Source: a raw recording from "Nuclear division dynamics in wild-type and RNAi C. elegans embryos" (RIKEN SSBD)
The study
A collection of 3D time-lapse DIC recordings of early C. elegans embryos, either wild type or with one gene silenced by RNAi, made to measure nuclear division dynamics. The entries seen here include two cls-2 RNAi embryos and four wild-type (N2) embryos.

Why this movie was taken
It is one recording of many, not chosen for what it shows, and may be uneventful. It films one embryo after RNAi of cls-2 (R107.6). Imaging is label-free DIC: there is no fluorescent marker, and grey levels reflect optical relief, not the amount of any molecule. The six panels are six focal planes of the same embryo, 3.5 µm apart, in reading order, so a nucleus can pass from one panel to the next. Scale 0.158 µm per pixel. There are 179 frames, 40 s apart, from 0 to 118.7 min; time since fertilisation is not recorded. Anterior is not marked. How strongly the gene was silenced is not stated. Each frame was shrunk and divided by its median brightness, so overall brightness changes cannot be interpreted. 26 frames are missing and appear black; these are gaps in this copy, not events.

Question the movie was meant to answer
When and where do nuclei divide in an early embryo after cls-2 RNAi, and how does this compare with wild type?

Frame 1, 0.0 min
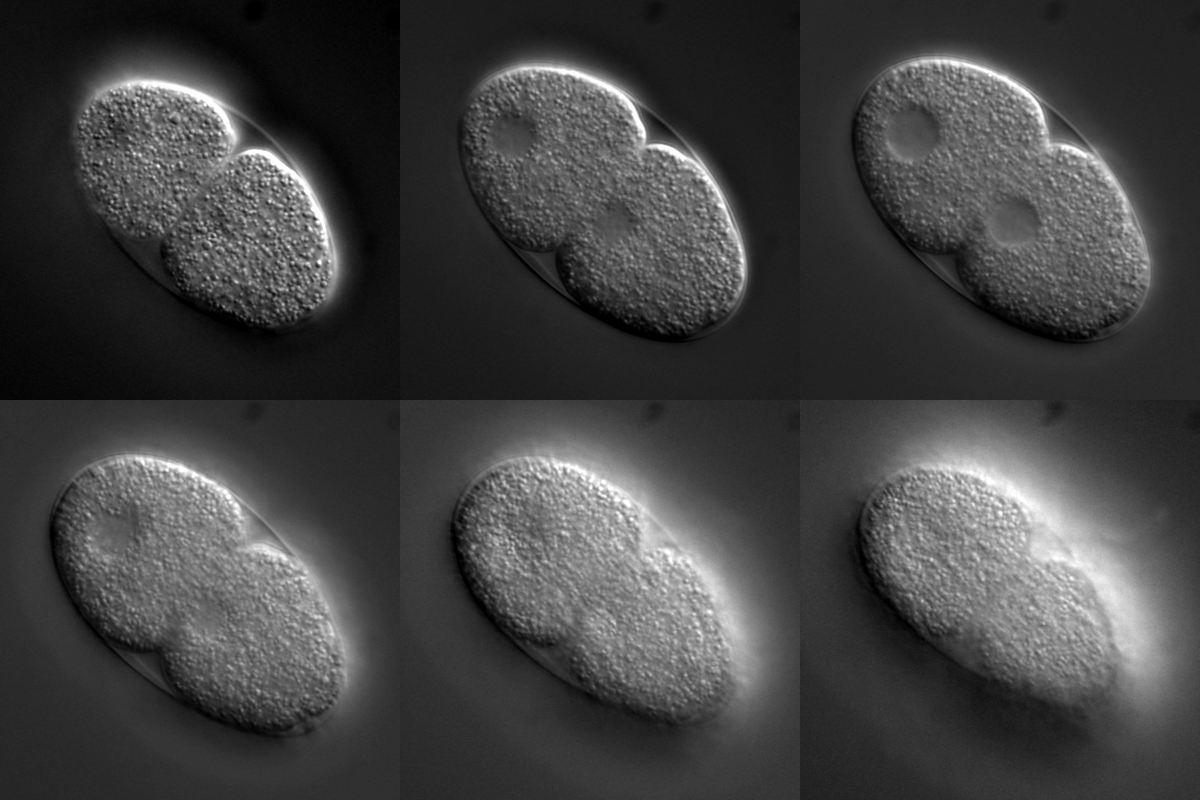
This is an early *C. elegans* embryo inside its eggshell. DIC shows yolk and lipid granules as coarse texture, while nuclei exclude them and appear as smooth discs. Normally the oocyte pronucleus migrates to the sperm pronucleus near the posterior pole, the joined pair centres and rotates, and a spindle divides the zygote into a larger AB and a smaller P1. CLS-2 is a CLASP that promotes microtubule polymerisation. In other work it acts at kinetochores and the central spindle, and its loss causes poorly assembled spindles, chromosome missegregation and sometimes failed cytokinesis. The movie tests how such loss alters nuclear division.

The embryo is probably still one cell, at pseudocleavage, when actomyosin contraction transiently pinches the zygote as polarity is set. Deep notches indent both sides, yet in the middle planes granular cytoplasm continues between them without a membrane; only the uppermost plane shows a boundary, where the furrow indents the surface. One nucleus lies near a pole and the other beside the furrow, matching a posterior sperm pronucleus and an oocyte pronucleus midway through migration. An early two-cell stage is the alternative: pronuclear meeting would exclude it. Both nuclei are round and intact, so neither is in mitosis. No spindle exists yet, and knockdown strength cannot be judged.

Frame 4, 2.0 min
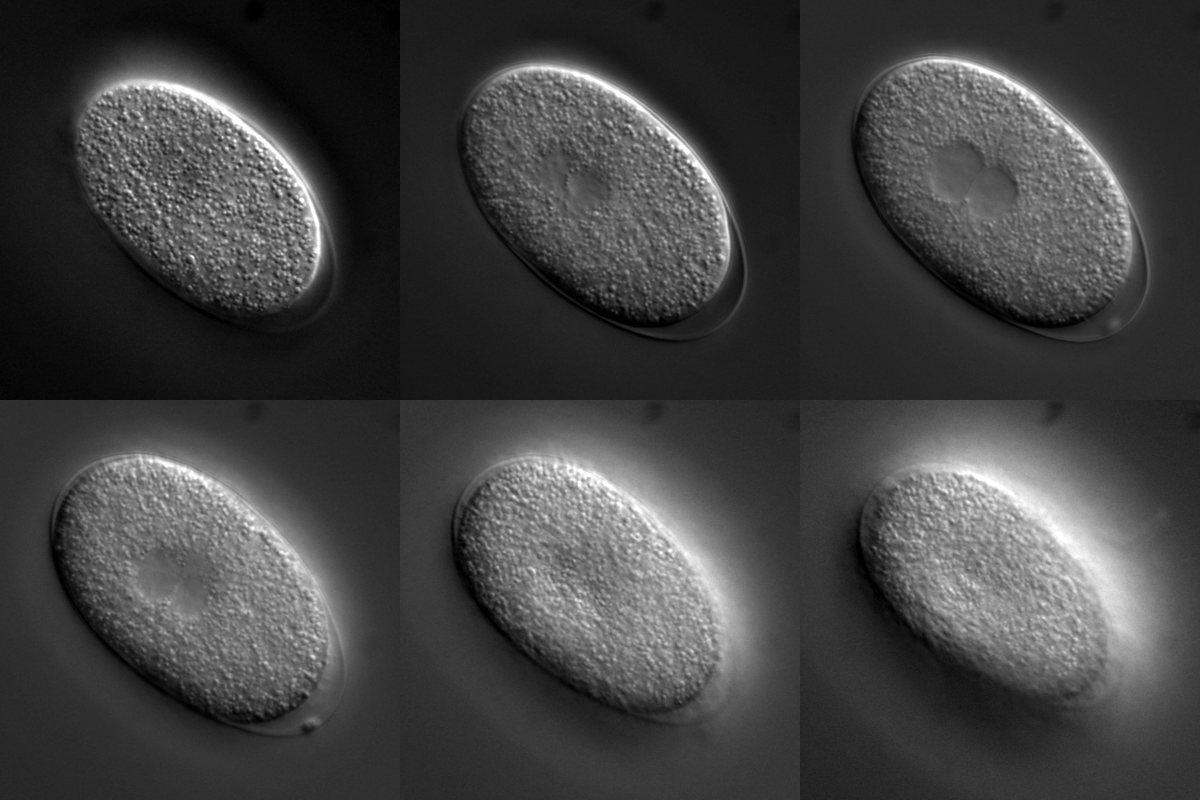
The embryo has passed through pronuclear meeting, which settles the earlier doubt: it is one cell, and the pinch was pseudocleavage. The oocyte pronucleus covered roughly 9 µm in the first 40 s, while the sperm pronucleus shifted only a little. They touched by 1.3 min and by 2.0 min had moved together almost to the cell centre. In other work, dynein hauls the oocyte pronucleus along astral microtubules from the sperm centrosomes, and centring uses the same asters; the late, fast approach fits that.

The furrow persisted at 0.7 min, then relaxed and vanished by 2.0 min as cortical contractility presumably fell. The rounding cell left a gap at the pole opposite the meeting site; a small body there is probably a polar body, supporting that end as anterior.

The pronuclei remain intact and lie end to end along the long axis, so rotation is not yet evident. Microtubules evidently still support migration, but the knockdown's effect on spindle assembly remains untested.

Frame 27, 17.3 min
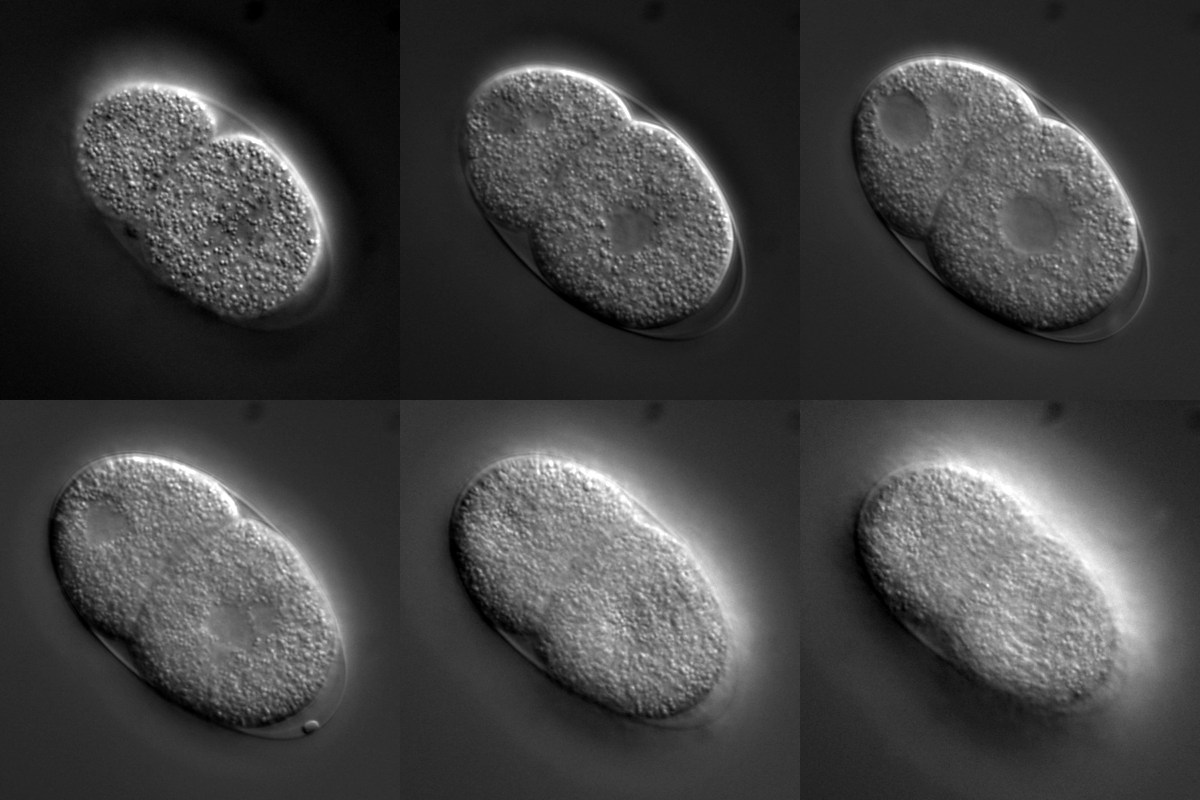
The zygote has divided asymmetrically into a larger AB, on the polar-body side, and a smaller P1, supporting the earlier assignment of anterior and showing that polarity still works. The pronuclei turned ragged at about 4.0 min as their envelopes broke down, and by 6.0–6.7 min an elongated clear region lay along the egg axis, so the spindle had aligned. Anaphase fell between 6.7 and 8.0 min, when furrows began to cut in with a clear zone in each half.

Both cells rebuilt round nuclei by about 13 min and are in interphase. AB's nucleus then moved deeper, by at least a focal plane, while P1's stayed near the posterior pole. The boundary spans the cells at mid-depth, so cytokinesis has probably succeeded.

Each cell also carries a second, smaller smooth sphere against its main nucleus: about 4–5 µm across in AB and 3 µm in P1, beside nuclei of roughly 9 and 7 µm. Both spheres are present from 14.7 to 17.3 min. Wild-type embryos of this set show single nuclei at this stage. The spheres are therefore probably micronuclei, formed around chromosomes left out of the main masses, as could follow when CLS-2 no longer guides kinetochore microtubules and the central spindle [PMC10005782]. Without a DNA marker, centrosome regions remain possible.

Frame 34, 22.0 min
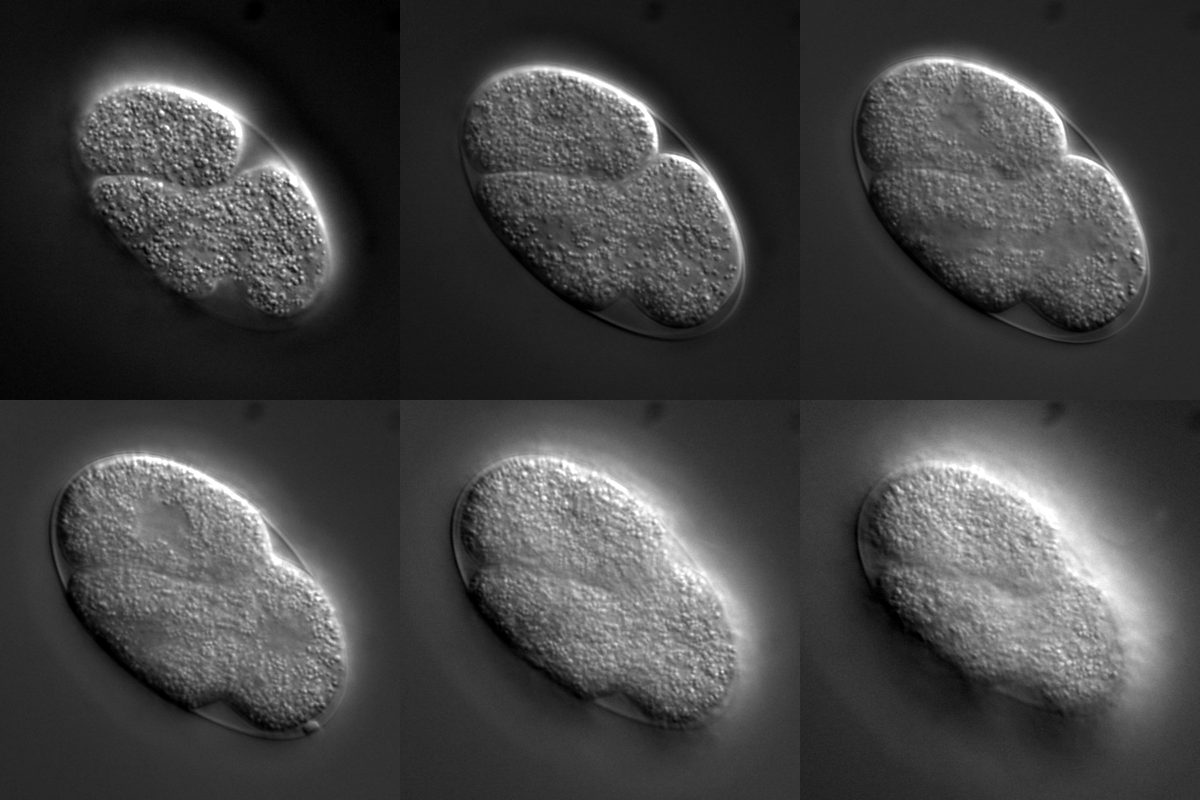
AB has divided its chromosomes ahead of P1 and is now starting to cleave. Its nucleus lost its outline around 18.7–20.0 min, consistent with envelope breakdown. By 21.3 min AB had become angular, probably early anaphase pulling and stiffening its cortex. In the next 40 s it elongated along a skewed axis, pushing one half alongside P1, which was displaced sideways; the P1–AB boundary swung round with it. In wild type, this skew places ABa anteriorly and ABp beside P1. A furrow now notches AB's free side between two clear zones, probably the spindle poles, but does not yet cross the cell.

P1's nucleus stayed round to 21.3 min while moving away from the posterior pole. It is now an irregular clearing, so P1 is probably entering mitosis 2–3 min after AB, much like the wild-type delay. The small extra spheres follow the same schedule: AB's was last seen at 18.0 min, as its nucleus broke down, and P1's stayed beside its nucleus to 20.0 min. This coupling to the nuclear cycle fits micronuclei, although a maturing centrosome cannot be excluded.

AB's anaphase elongation is vigorous, but chromosome segregation is not resolved; completion of the furrow would better test the central spindle.

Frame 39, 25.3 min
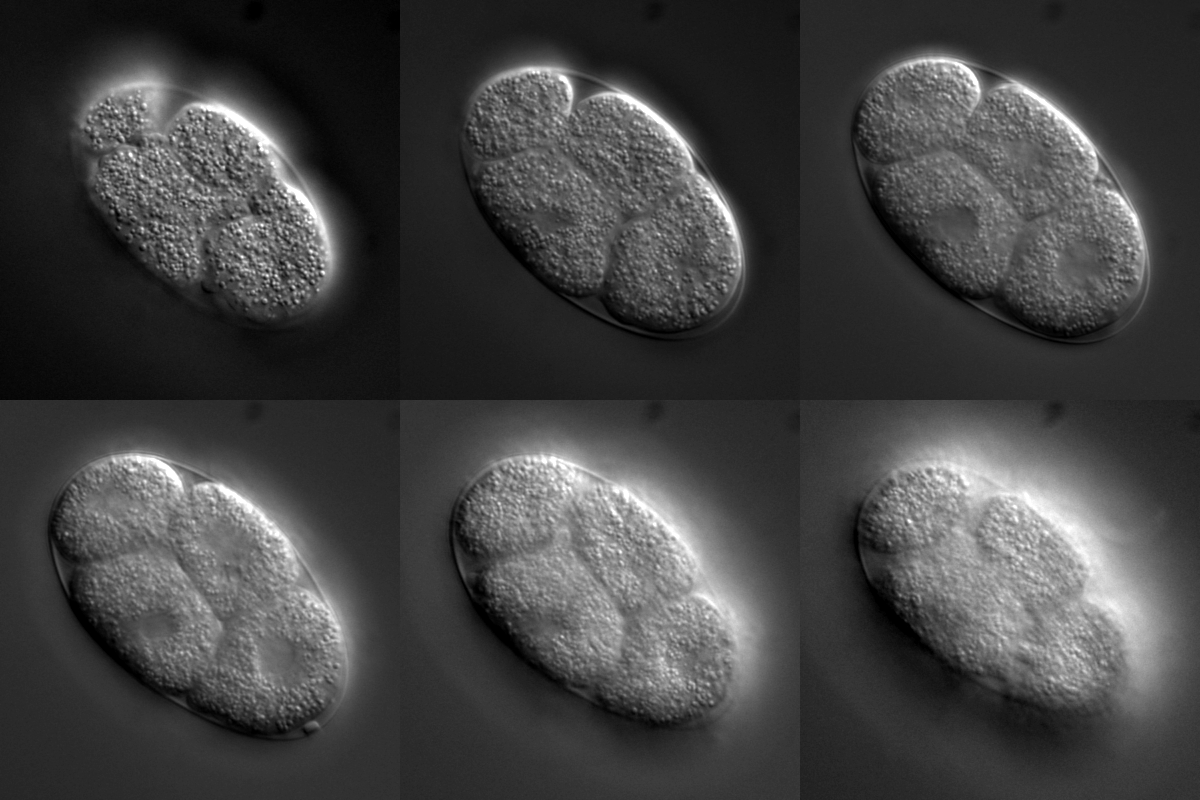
The embryo has reached the four-cell stage, because both AB and P1 completed their cleavages. AB's furrow already crossed the upper planes by 22.7 min and separated its daughters through most of the depth by 23.3–24.0 min, which answers the earlier question about whether it would finish. P1 elongated along the egg's long axis while its clearing stretched out, then furrowed by 24.7 min, about 2.7 min behind AB. Its furrow was deeper in the lower planes before a boundary spanned most planes at 25.3 min, so contractile-ring closure was probably lopsided.

P1 divided unequally: the smaller P2 caps the posterior pole, and the larger EMS wedges in opposite ABp and contacts ABa. This diamond matches wild type and sets the dorsal–ventral axis; in other work, P2 contact lets Notch signalling specify ABp.

ABa and ABp are rebuilding nuclei amid radially arranged granules, probably around persisting asters. Cytokinesis therefore still works after cls-2 RNAi. Astral microtubules help place the contractile ring as well as the central spindle does [PMC7571700], so this does not show that the central spindle is intact, and segregation errors remain unresolved.

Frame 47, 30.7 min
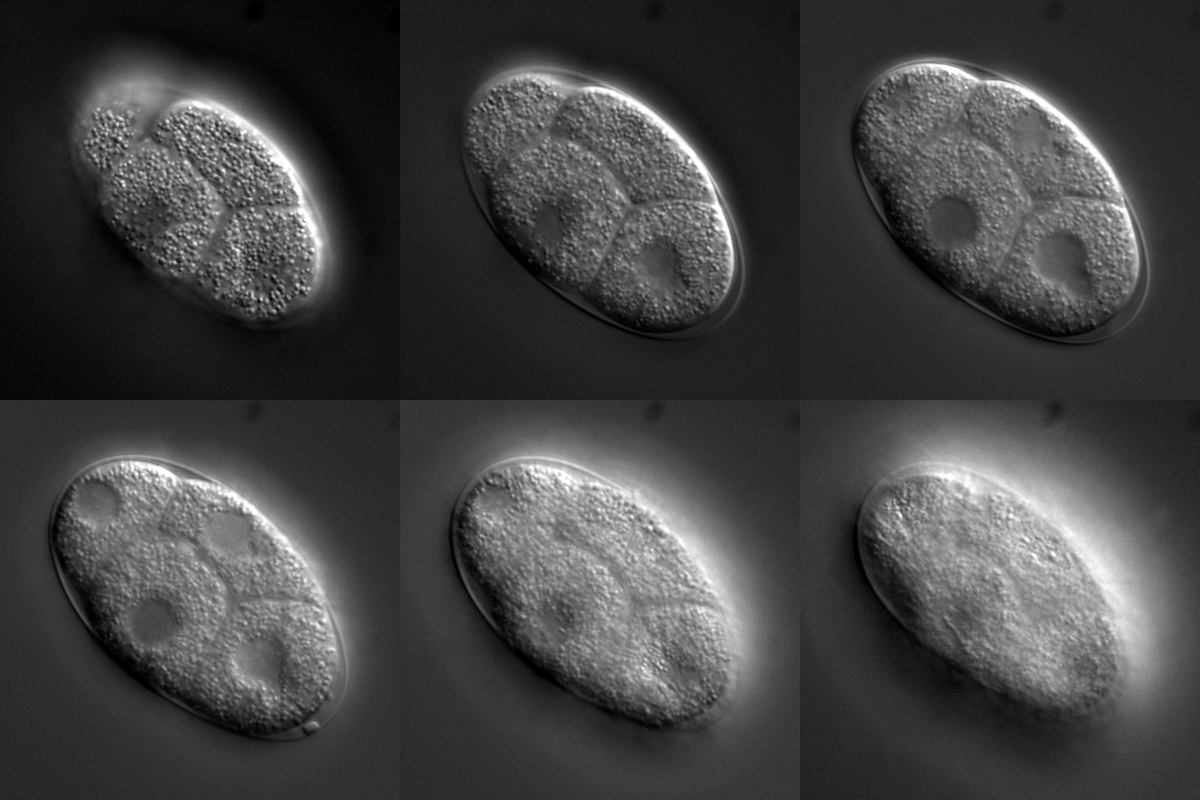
All four cells are in interphase, rebuilding nuclei and settling against one another; no new division occurs. ABa and ABp lead: their small clearings at 25.3 min enlarge into broad nuclei spanning several planes. EMS and P2 follow, with nuclei clear by about 28.7 min, keeping the lag set when P1 divided after AB. Nuclear import probably drives this swelling. P2's nucleus is smallest and lies near the posterior cortex.

Contacts also change. The cleft between EMS and ABa smooths out by about 30 min, and the deep P2–EMS cleft closes mainly after 28.7 min. P2 flattens while ABp becomes convex toward P2 and EMS, probably because cortical tension falls after cytokinesis and adhesion spreads the contacts. P2 still touches ABp, as Notch signalling requires.

By about 29 min ABa's nucleus carries a smaller smooth sphere, about 3 µm across, on its anterior side. It resembles the extra spheres in AB and P1 and may be another micronucleus, which would mean that segregation errors continue. A centrosome region enlarging as ABa nears prophase is the alternative. The other three cells each show one main nucleus, though small errors could escape DIC.

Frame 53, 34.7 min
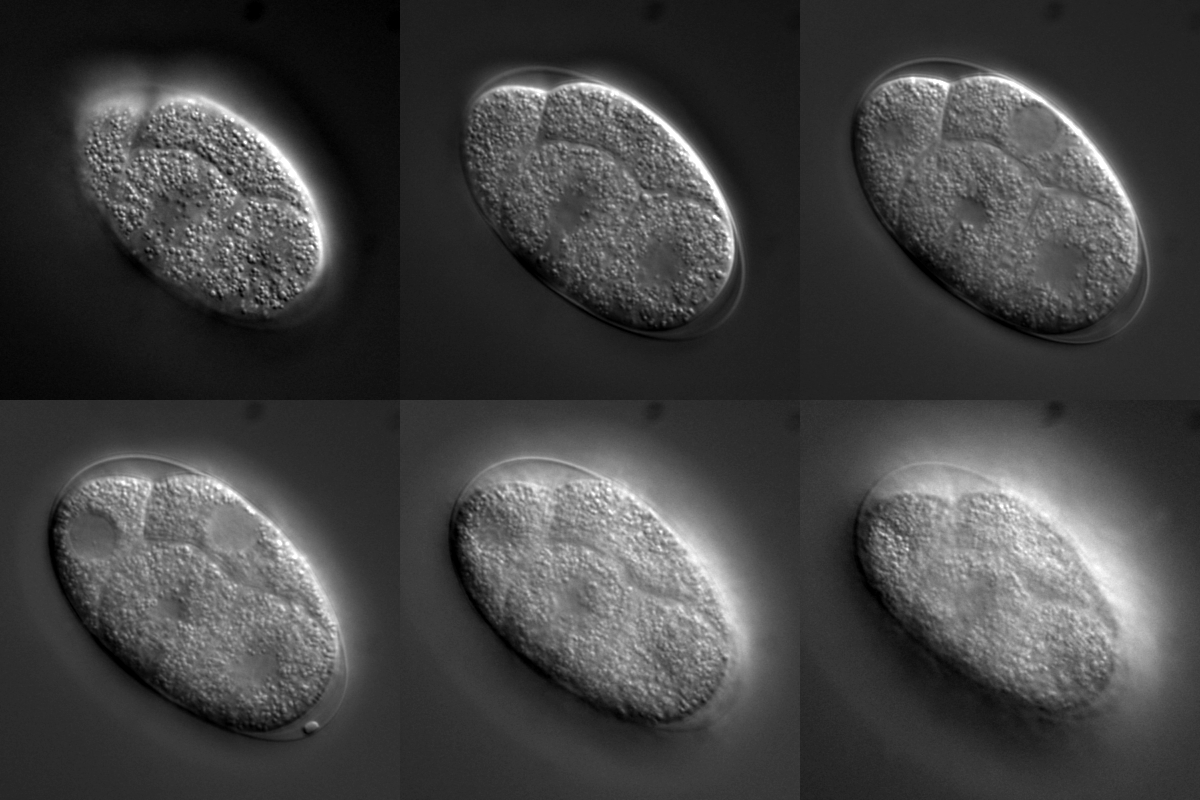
ABa and ABp are entering mitosis nearly together, while EMS and P2 remain in interphase. The ABp nucleus moves inward, then loses its smooth outline around 33.3 min; ABa's fades by 34.0–34.7 min, as expected when envelopes break down and granules mix in. This strengthens the earlier hint of prophase. ABp's remaining clearings span the upper to lower planes, so its spindle may be lining up through the depth, roughly left–right as in wild type, but no spindle is resolved.

EMS and P2 keep round nuclei, and P2's has grown noticeably, probably through continued import. This preserves the AB-first timing.

EMS and P2 also draw away from the posterior eggshell, mainly by 32.0 min, and their shared border straightens, while ABp presses further into EMS. The ABa–ABp border becomes hard to trace in most planes. It has probably tilted as the cells rearranged, but furrow regression, plausible after CLS-2 loss, cannot be excluded; their coming divisions should tell.

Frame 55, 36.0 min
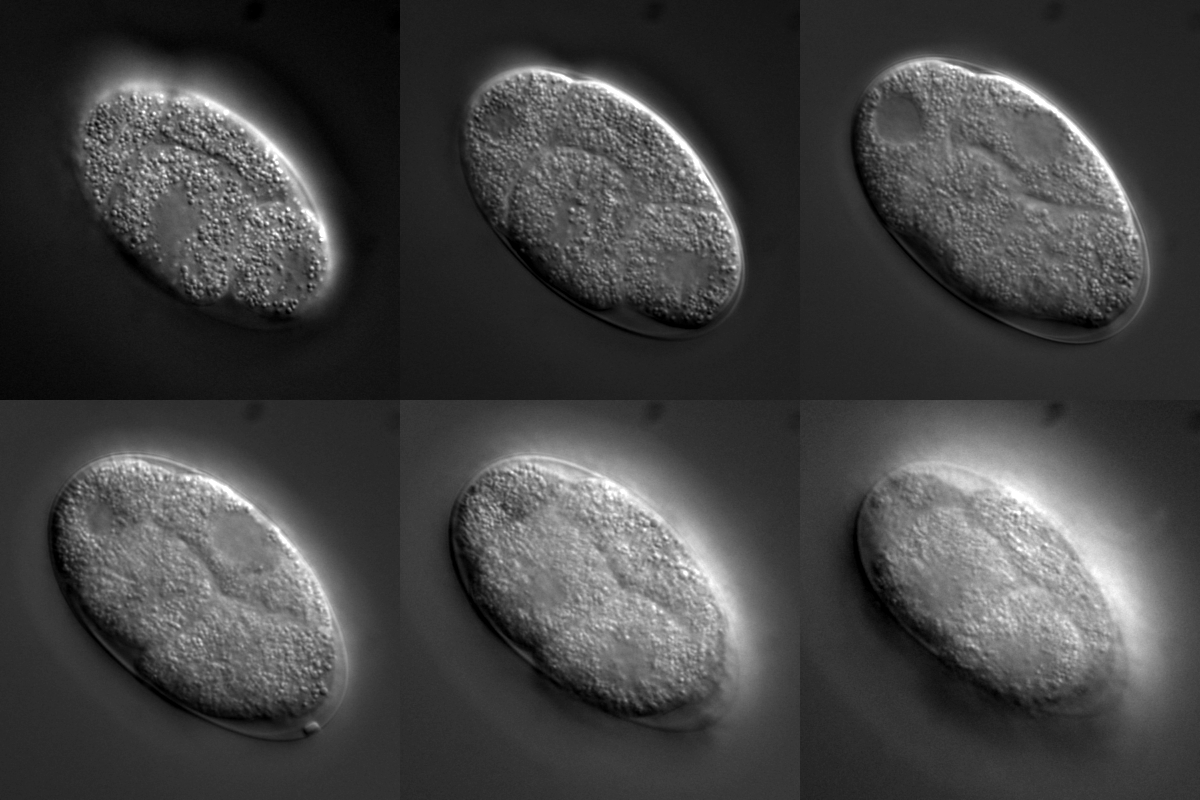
ABa and ABp are probably in anaphase, pulling their chromosomes apart through the depth of the embryo, roughly left–right as in wild type. The small central clearings at 34.7 min give way to larger clear zones in the uppermost and lower planes, while granules fill much of ABp's mid-depth. ABa's upper zone lies nearer the anterior pole than its lower one, so its spindle may be skewed, as happens in wild type when left–right asymmetry is set. Cytokinesis would now cut roughly parallel to the image planes, so its furrow is hard to see here.

The ABa–ABp border returns faintly by 35.3 min and deepens into a cleft by 36.0 min in the upper planes, making furrow regression unlikely.

EMS and P2 keep round interphase nuclei, but between 35.3 and 36.0 min they spread into the space at the posterior pole and their outer cleft flattens. The dividing AB cells probably push them there. Segregation accuracy remains unresolved.

